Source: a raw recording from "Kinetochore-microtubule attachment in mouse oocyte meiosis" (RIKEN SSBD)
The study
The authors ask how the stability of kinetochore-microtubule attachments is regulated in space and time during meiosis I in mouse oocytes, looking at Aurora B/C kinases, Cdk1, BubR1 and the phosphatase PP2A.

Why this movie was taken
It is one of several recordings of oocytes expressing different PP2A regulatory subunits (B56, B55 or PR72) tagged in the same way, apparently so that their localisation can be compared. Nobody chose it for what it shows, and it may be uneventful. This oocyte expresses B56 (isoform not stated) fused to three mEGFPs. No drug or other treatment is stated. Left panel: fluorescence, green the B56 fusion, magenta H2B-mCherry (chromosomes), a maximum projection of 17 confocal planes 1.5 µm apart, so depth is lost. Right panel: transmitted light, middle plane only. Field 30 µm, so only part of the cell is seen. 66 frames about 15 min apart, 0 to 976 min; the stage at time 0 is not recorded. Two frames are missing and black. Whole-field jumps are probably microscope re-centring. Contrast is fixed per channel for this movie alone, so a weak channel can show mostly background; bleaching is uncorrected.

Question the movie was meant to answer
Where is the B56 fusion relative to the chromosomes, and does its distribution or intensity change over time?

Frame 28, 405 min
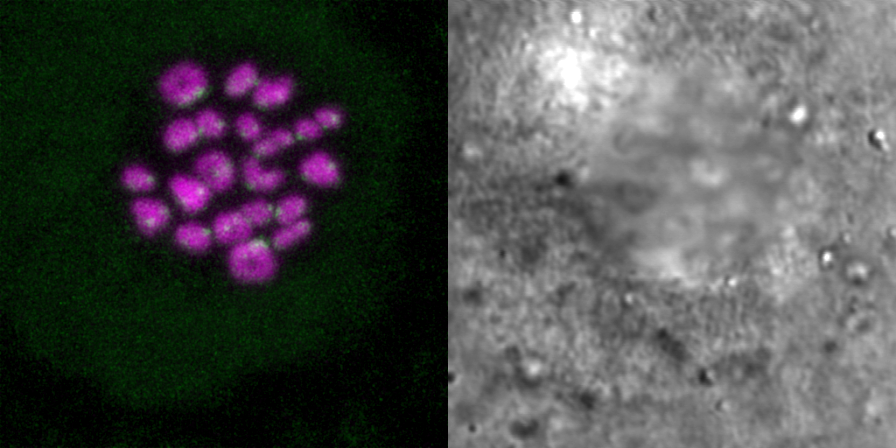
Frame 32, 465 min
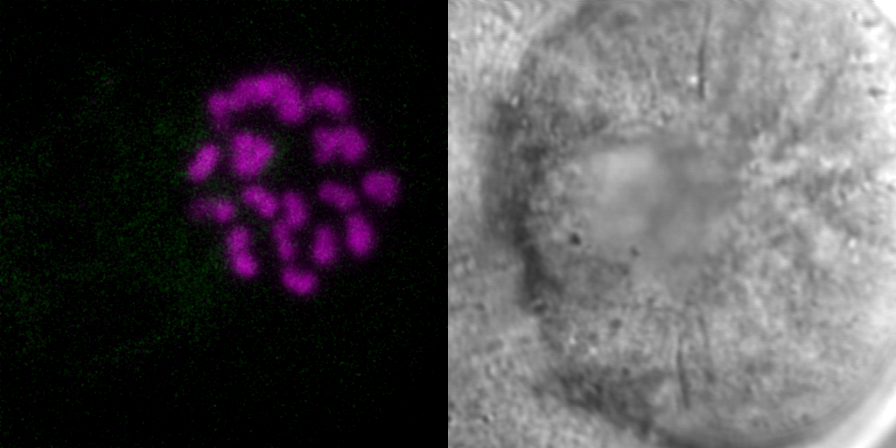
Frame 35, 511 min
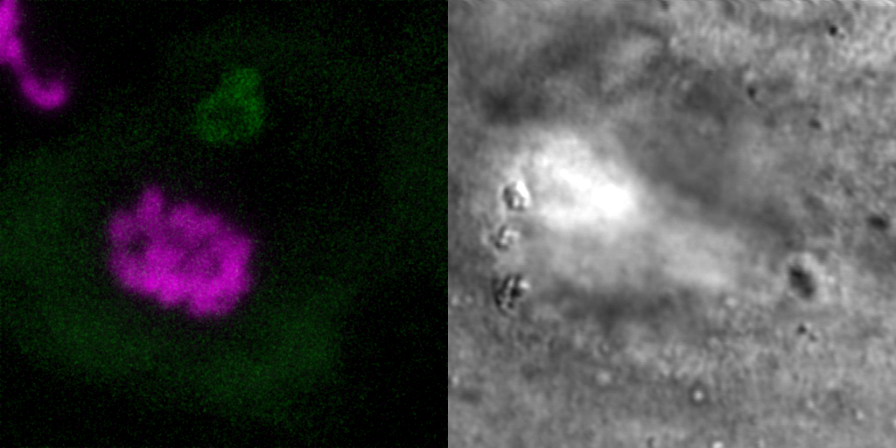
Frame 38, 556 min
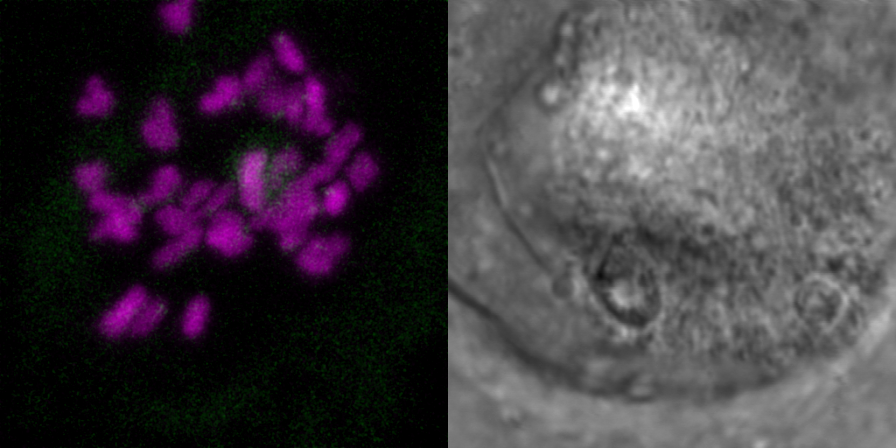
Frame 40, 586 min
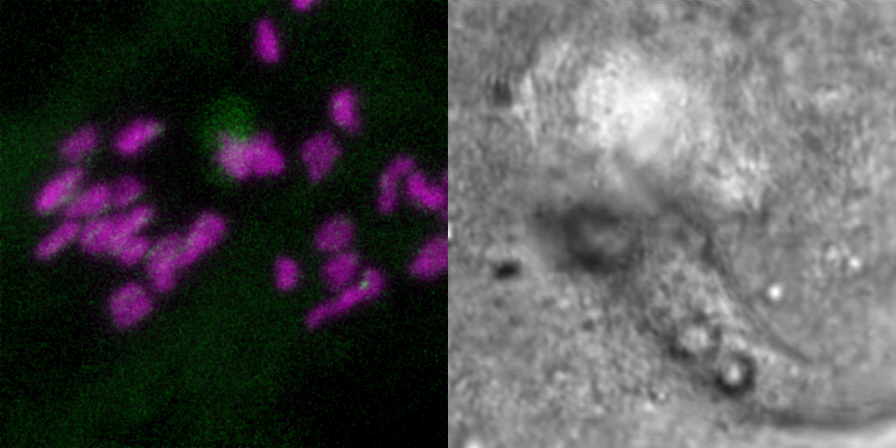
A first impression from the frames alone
B56 leaves the chromosomes at anaphase I and gathers in one compact midzone-like body. Seen: B56 spots on bivalents at 435 min are undetectable by 465 min. By 496 min the brightest B56 signal is a single H2B-free body between the two sets. It is uneven, with a brighter lobe at 496 min and a paler interior at 511 min, and at 526 min it has a sharp flat border facing the compact oocyte set. It shrinks and brightens to 541 min, then fades. Established: PP2A-B56 acts on the anaphase central spindle in other cells. Inference: in the oocyte the phosphatase may switch from kinetochores to the midzone and help compact it. The uneven, flat-edged shape could mean B56 fills only part of the midzone, or sits on the oocyte side. A depth change contributes to the drop at 465 min, so the timing of loss is less secure than the body itself.

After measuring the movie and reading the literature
Phosphatase subunit B56 gathers between separating egg chromosomes
In the three mouse egg cells whose division could be followed, a fluorescent version of the phosphatase subunit B56 gathered into a compact body after the chromosomes separated, and in the one seen face-on this was a ring about 5.5 µm wide that lasted at least five and a half hours, resembling the midbody left by cell division.

Identity first: no microtubule or midbody marker and no 3mEGFP-only oocyte was filmed, so 'midbody' below is inference from shape, place and time.

PP2A-B56 is known in mouse oocytes as a kinetochore and centromere phosphatase. Here the tagged B56 takes up a second place after chromosomes separate. In the main movie chromosomal green starts to fall by 450 min, from 95 to 58 between frames 29 and 31, while H2B and cytoplasm change little. Frame 32 is confounded by depth, but at frames 34-36 chromatin is darker in green than cytoplasm while H2B is bright. This loss is clear in one oocyte only. From frame 33 an H2B-free body stands out, absent in seven metaphase frames scored the same way. It lies on the line between the sets at frame 34 but 9 µm off it at frame 35. Steady shrinkage, fading and a flat oocyte-side border are not secure in a projection of a rotating cell.

All three B56 oocytes with usable anaphase frames show a body; a fourth, L2, has mostly black frames there. The cleanest is L12: nothing at frame 24, although the sets are apart, then at frame 25 a bright body halfway between them, beside the cleft. When seen face-on it is a ring about 5.5 µm wide, still in view about 330 min after it appeared. L13 begins as a plate of separate streaks. The ring and long life are each seen in one oocyte; profiles in the other two do not show a ring, at low signal or at the field edge. The one dividing B55 oocyte with the same tag has no comparable body, but its noise could hide a weak one.

Shape, place and lifetime fit the mouse meiotic midbody. Precedents exist: worm oocytes move B56 to the central spindle at anaphase I, and HeLa midbodies hold PP2A-B', which binds phosphorylated RACGAP1. What is left as new is the mouse oocyte and, from one cell, a lasting ring. I found no earlier report of this, but the source paper could not be opened, and Figure S3A may contain such frames.

Projection can distort size, position and hollow shape, but not readily create this object three times. The first reader's relocation stands; the compaction role is untested. Next: endogenous B56 with MKLP1 and tubulin, 3mEGFP alone, and an LxxIxE-binding mutant.

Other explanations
1. Tag-driven or overexpression accumulation (about 12%): no 3mEGFP-alone control. In the B55 oocyte with the same tag, the blob filter stays at z 4-6 in metaphase and 4-7 in frames 30-41, against 10-72 for B56 bodies. This is against the tag alone, but it is one oocyte with brighter cytoplasm and different contrast, its noise would hide a body as weak as the main movie's, and its small rise to 6-7 at frames 31-32 sits in a cytoplasmic gradient. 2. Debris, aggregate or autofluorescence (about 5%): against, a body at the same stage in 3 of 3 oocytes, streaks in one and a ring in another. 3. Depth or projection: explains the frame 32 drop, contributes to size changes and uncertain position, and can hide a hollow; it cannot easily create a bright H2B-free object in three oocytes. 4. B56 on only the oocyte side of the midzone: the uneven, pale-centred and wedge-like shapes could equally be a tilted ring or bowl; neither is decided. 5. Broader spindle affinity: L13 has a separate elongated green patch beside the prometaphase chromosomes (frames 11-17), so the midzone is not the only non-chromosomal site. I do not know what it is.

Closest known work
Nearest: PMC7787666 (opened): C. elegans oocytes, endogenous GFP-tagged B56 subunits go from the midbivalent to the central spindle at anaphase I, dependent on the BUB-1 LxxIxE motif. Same: B56 at the meiosis I midzone. Differs: worm; no lasting ring in the passages read. Left as new: the same in a mouse oocyte, and one case of a lasting ring. PMC5586252 (opened): HeLa, PP2A A, C and B'gamma1 at the midbody dark zone and bulge, binding phospho-RACGAP1. Same: B56 family at a midbody. Differs: mitotic human cells. PMC10654508 (opened): mouse oocyte midbody, MKLP1/RACGAP1 ring and cap. Same: place, time, ring. Differs: no B56 or PP2A in the passages found. PMC12357305 (opened): review proposing that KIF4A redirects PP2A-B56 to the central spindle once BubR1 leaves. Differs: not oocyte data. PMC7108865 (opened): cites Bastos 2014 for KIF4A-PP2A-B56 at the central spindle; Bastos 2014 itself not found. PMC7072534 (opened): review of PP2A-B56 in mouse oocytes; no midzone or midbody passage found. PMC5432312 (opened): B55alpha diffuse in mouse oocytes after GVBD, agreeing with the B55 movie. PMC13689505 (opened): midbody remnant review; no B56 passage. PMC8013787 (opened): no mouse B56 midzone passage.

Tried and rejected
Frame 32 as evidence of loss: rejected, all green falls there. 'Brightens then fades' as recruitment and removal: rejected, summed signal shows no clear trend and the body leaves the field. Ring in the main movie: not found by radial profile, and thresholds at frames 34-35 merged with cytoplasm, although the same method finds it in L12. Ring in L13: not found, body cut by the field edge. L2 as a replicate: too many black frames; its blob score reaches 9 at frame 35 only at the image corner. PR72 L11 as a negative: no anaphase. Blob filter in L13 gives z 8-9 at frames 20-27, before the body, so its baseline is higher than elsewhere. Last literature search refused, quota used.

